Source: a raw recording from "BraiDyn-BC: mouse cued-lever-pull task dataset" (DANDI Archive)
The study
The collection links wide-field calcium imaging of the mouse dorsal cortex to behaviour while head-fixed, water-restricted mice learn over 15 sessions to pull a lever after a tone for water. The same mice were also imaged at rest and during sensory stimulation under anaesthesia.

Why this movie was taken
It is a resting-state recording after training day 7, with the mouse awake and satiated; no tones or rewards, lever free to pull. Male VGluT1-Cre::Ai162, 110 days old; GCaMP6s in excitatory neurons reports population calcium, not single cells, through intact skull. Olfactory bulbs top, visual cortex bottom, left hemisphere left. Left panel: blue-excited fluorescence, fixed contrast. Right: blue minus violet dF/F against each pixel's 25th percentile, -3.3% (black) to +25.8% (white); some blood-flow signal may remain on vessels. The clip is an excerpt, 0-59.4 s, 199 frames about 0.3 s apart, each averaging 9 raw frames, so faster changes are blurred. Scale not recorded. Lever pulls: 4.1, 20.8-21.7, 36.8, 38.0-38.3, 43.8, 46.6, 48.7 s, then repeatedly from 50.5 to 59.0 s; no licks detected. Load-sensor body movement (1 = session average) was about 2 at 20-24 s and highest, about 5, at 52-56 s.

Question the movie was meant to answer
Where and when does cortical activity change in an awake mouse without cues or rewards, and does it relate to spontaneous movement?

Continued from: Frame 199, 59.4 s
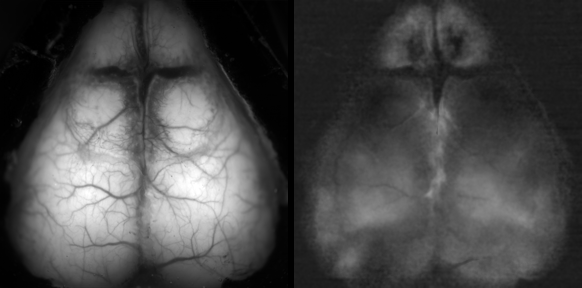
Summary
Excitatory neurons of the dorsal cortex form linked sensory, motor and association areas, driven by thalamic, local and callosal input and tuned by arousal; GCaMP6s sums their activity over about a second. The cortex alternated between local activity and broad somatosensory responses. Visual cortex was active on one side (right at 0.0, 27 and 30.9 s, left at 11-13 s) or both (3.6, 14.1, 19.8 s). Paired anterolateral frontal patches appeared at 9.0, 24-27, 33 and 40-41 s, usually with posterolateral or visual activity.

Limb and trunk cortex of both hemispheres responded around pulls (4.5, 21.9, 37.2, 38.4, 44.4 and 46.8 s), and also without them (16.2 and 28.2 s), when the load sensor recorded body movement. Some responses gave way to deep troughs (19.2, 30.9 s). Repeated pulling from 50.5 s sustained activity, strongest near 54.9 s and declining before the pulls ended. Sensory feedback plus arousal probably drives these responses, while venous blood distorts some changes.

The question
The movie answers this partly. Without cues or rewards, activity changes in visual, frontal, somatosensory and posterolateral cortex. Limb-trunk cortex relates best to movement: its 2 s averages follow the load sensor closely (r about 0.9, and 0.8 before the final pulling). It rises around the pulls, without pulls when body movement rose (16.2, 28.2 s), and most during the greatest movement (52-56 s). Medial frontal cortex rises with it, to about 15% against 25%, and anterolateral cortex reaches 7% during the 20.8-21.7 s pull. These rises are broad, so motor recruitment, spread light and blood cannot be separated. Anterolateral activity also occurs away from pulls (27, 33 s), and visual activity shows no consistent relation to them before 50 s. Feedback need not be the only drive: in mice pulling a lever by choice, limb cortex carried the most information about coming pulls (PMC9671502). The sinus artefact also follows movement closely, without a sideways shift of the vessels, so venous or in-depth change is likelier. One minute from one mouse cannot establish cause.

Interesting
1. The olfactory bulbs brighten with, and often slightly after, broad somatosensory responses (16.2, 22.5, 28.5 s), possibly because arousal recruits sniffing. Their link to body movement also appears in resting clips from two other mice, so confidence is fairly high for the coupling but low for a neuronal cause, since the bulbs also change too fast for GCaMP6s decay (58.5-58.8 s). Recording respiration and comparing with mice expressing calcium-insensitive GFP would test this.

2. Left and right visual cortex often act separately (0.0, 11-13, 27, 30.9, 35.1 s). Their signals correlate at 0.65 here and 0.5 in this mouse on another day, but above 0.9 in two other resting mice, so this may be a trait of this animal or its view. Confidence is fairly high in the asymmetry, low in its source. Recording in darkness with eye tracking, then silencing one visual thalamus, would test it.

3. Anterolateral frontal and visual areas are active together while limb-trunk cortex is low (33, 41.4 s). This could be a recurring network state, or orofacial movement. Confidence is moderate in the pattern, low in the mechanism; delayed blood absorption may deepen the trough. Face video, longer recordings and separate haemodynamic imaging would distinguish these.

